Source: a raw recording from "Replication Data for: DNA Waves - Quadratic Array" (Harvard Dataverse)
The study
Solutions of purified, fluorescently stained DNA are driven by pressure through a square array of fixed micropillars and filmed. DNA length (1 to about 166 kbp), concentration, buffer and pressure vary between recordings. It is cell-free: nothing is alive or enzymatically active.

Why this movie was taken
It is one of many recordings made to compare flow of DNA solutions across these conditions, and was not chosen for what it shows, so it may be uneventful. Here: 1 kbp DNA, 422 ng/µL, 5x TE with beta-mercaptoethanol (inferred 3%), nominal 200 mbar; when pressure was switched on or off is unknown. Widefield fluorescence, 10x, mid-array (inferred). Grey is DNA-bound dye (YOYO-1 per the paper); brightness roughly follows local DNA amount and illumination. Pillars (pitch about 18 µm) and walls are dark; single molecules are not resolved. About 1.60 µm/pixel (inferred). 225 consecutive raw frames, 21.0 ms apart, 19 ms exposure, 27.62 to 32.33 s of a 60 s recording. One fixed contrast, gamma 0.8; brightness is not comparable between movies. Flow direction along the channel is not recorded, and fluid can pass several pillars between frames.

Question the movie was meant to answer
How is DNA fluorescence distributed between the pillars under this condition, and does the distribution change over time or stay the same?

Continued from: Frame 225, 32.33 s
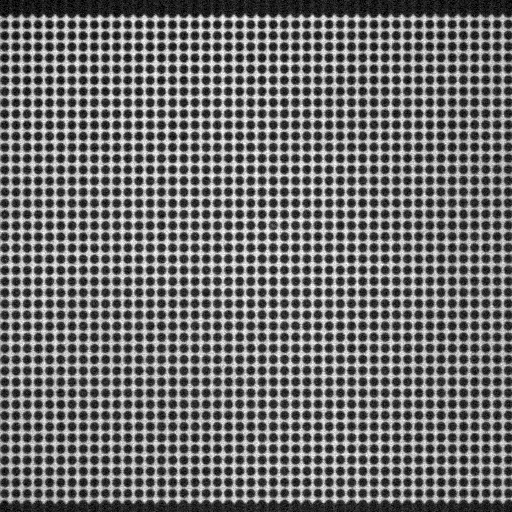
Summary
This is a cell-free solution: pressure drives dyed 1 kbp DNA duplexes through a square pillar lattice, where shear and repeated narrowing can align or stretch polymers. If molecules hold that deformation from pillar to pillar, elastic stress can destabilise the flow and redistribute DNA. Here no such redistribution was seen. From 27.62 to 32.33 s, YOYO-1 signal stayed even across the pore space, with no travelling bands or bright pillar sides. Flow was visible only from 29.41 to 29.60 s, when one bright object, probably an aggregate or debris, ran straight along a single lane at about 4 mm/s, left to right. Similar objects moved at about 0.9 and 2 mm/s under 50 and 100 mbar, so speed rose nearly in proportion to pressure. At 4 mm/s, liquid in the fast lanes crosses the view about every 0.2 s. I estimate that the duplexes relax in a few tenths of a millisecond or less, against about 4.5 ms per pillar spacing, so they probably lose most deformation between pillars. In other work, DNA shorter than the row spacing formed no waves (PMC10893274). The mechanism is inferred; molecular shape and stress were not measured.

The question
DNA fluorescence is distributed nearly uniformly between the pillars and stays so. The movie answers this clearly at the scale of whole gaps and larger, for these 4.7 s: each lane's share of the signal held to within about 0.2%, and a travelling band of that strength would have been detected. The dimming of about 12% toward the downstream end is the same from 50 to 2000 mbar, so it is optical rather than bleaching or a loss of DNA. The uniformity is not perfect: relative to the 50 mbar recording, some lanes differ by up to about 4%, steadily and along the whole view. Depleted skins thinner than a pixel, and unevenness blurred by motion during the exposure, could be missed. The frames do not show why the distribution is even or exclude vortices of uniformly mixed DNA.

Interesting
Faint stripes run along the flow: lanes beside the walls are slightly brighter, and a group on one side of mid-channel slightly dimmer, than at 50 mbar. At 1500 and 2000 mbar the lane-to-lane differences are larger and drift by about 1% in 4.7 s, whereas here they stay fixed. I am confident of the pattern, but not of its cause: unevenness inherited from upstream is likely, and pressure altering the channel is possible. Imaging the inlet and repeating pressures in mixed order could separate these.

The bright object (29.41 to 29.60 s) could be condensed DNA, a long contaminating molecule or dye-binding debris. I am confident that it moved with the flow, but unsure what it is. DNase treatment, filtration and a size check on a gel could identify it; added tracer beads would show whether its lane is representative.

One mid-array pillar stays slightly less dark than its neighbours throughout, and equally so from 50 to 2000 mbar. A moulding defect, solution seeped over its end or firmly adsorbed DNA is plausible. I am confident that the feature is fixed, but not of its cause. Imaging before filling, after rinsing and at several focal depths could separate these.

The sheltered gaps between successive pillars in a row are about 5% brighter than the narrow points of the open lanes. The difference is similar at every pressure compared, so it is probably geometry or optics, and slow liquid neither traps nor excludes DNA noticeably. My confidence is moderate because blur could hide a few percent. Confocal imaging during a switch from dyed to undyed DNA would measure exchange.

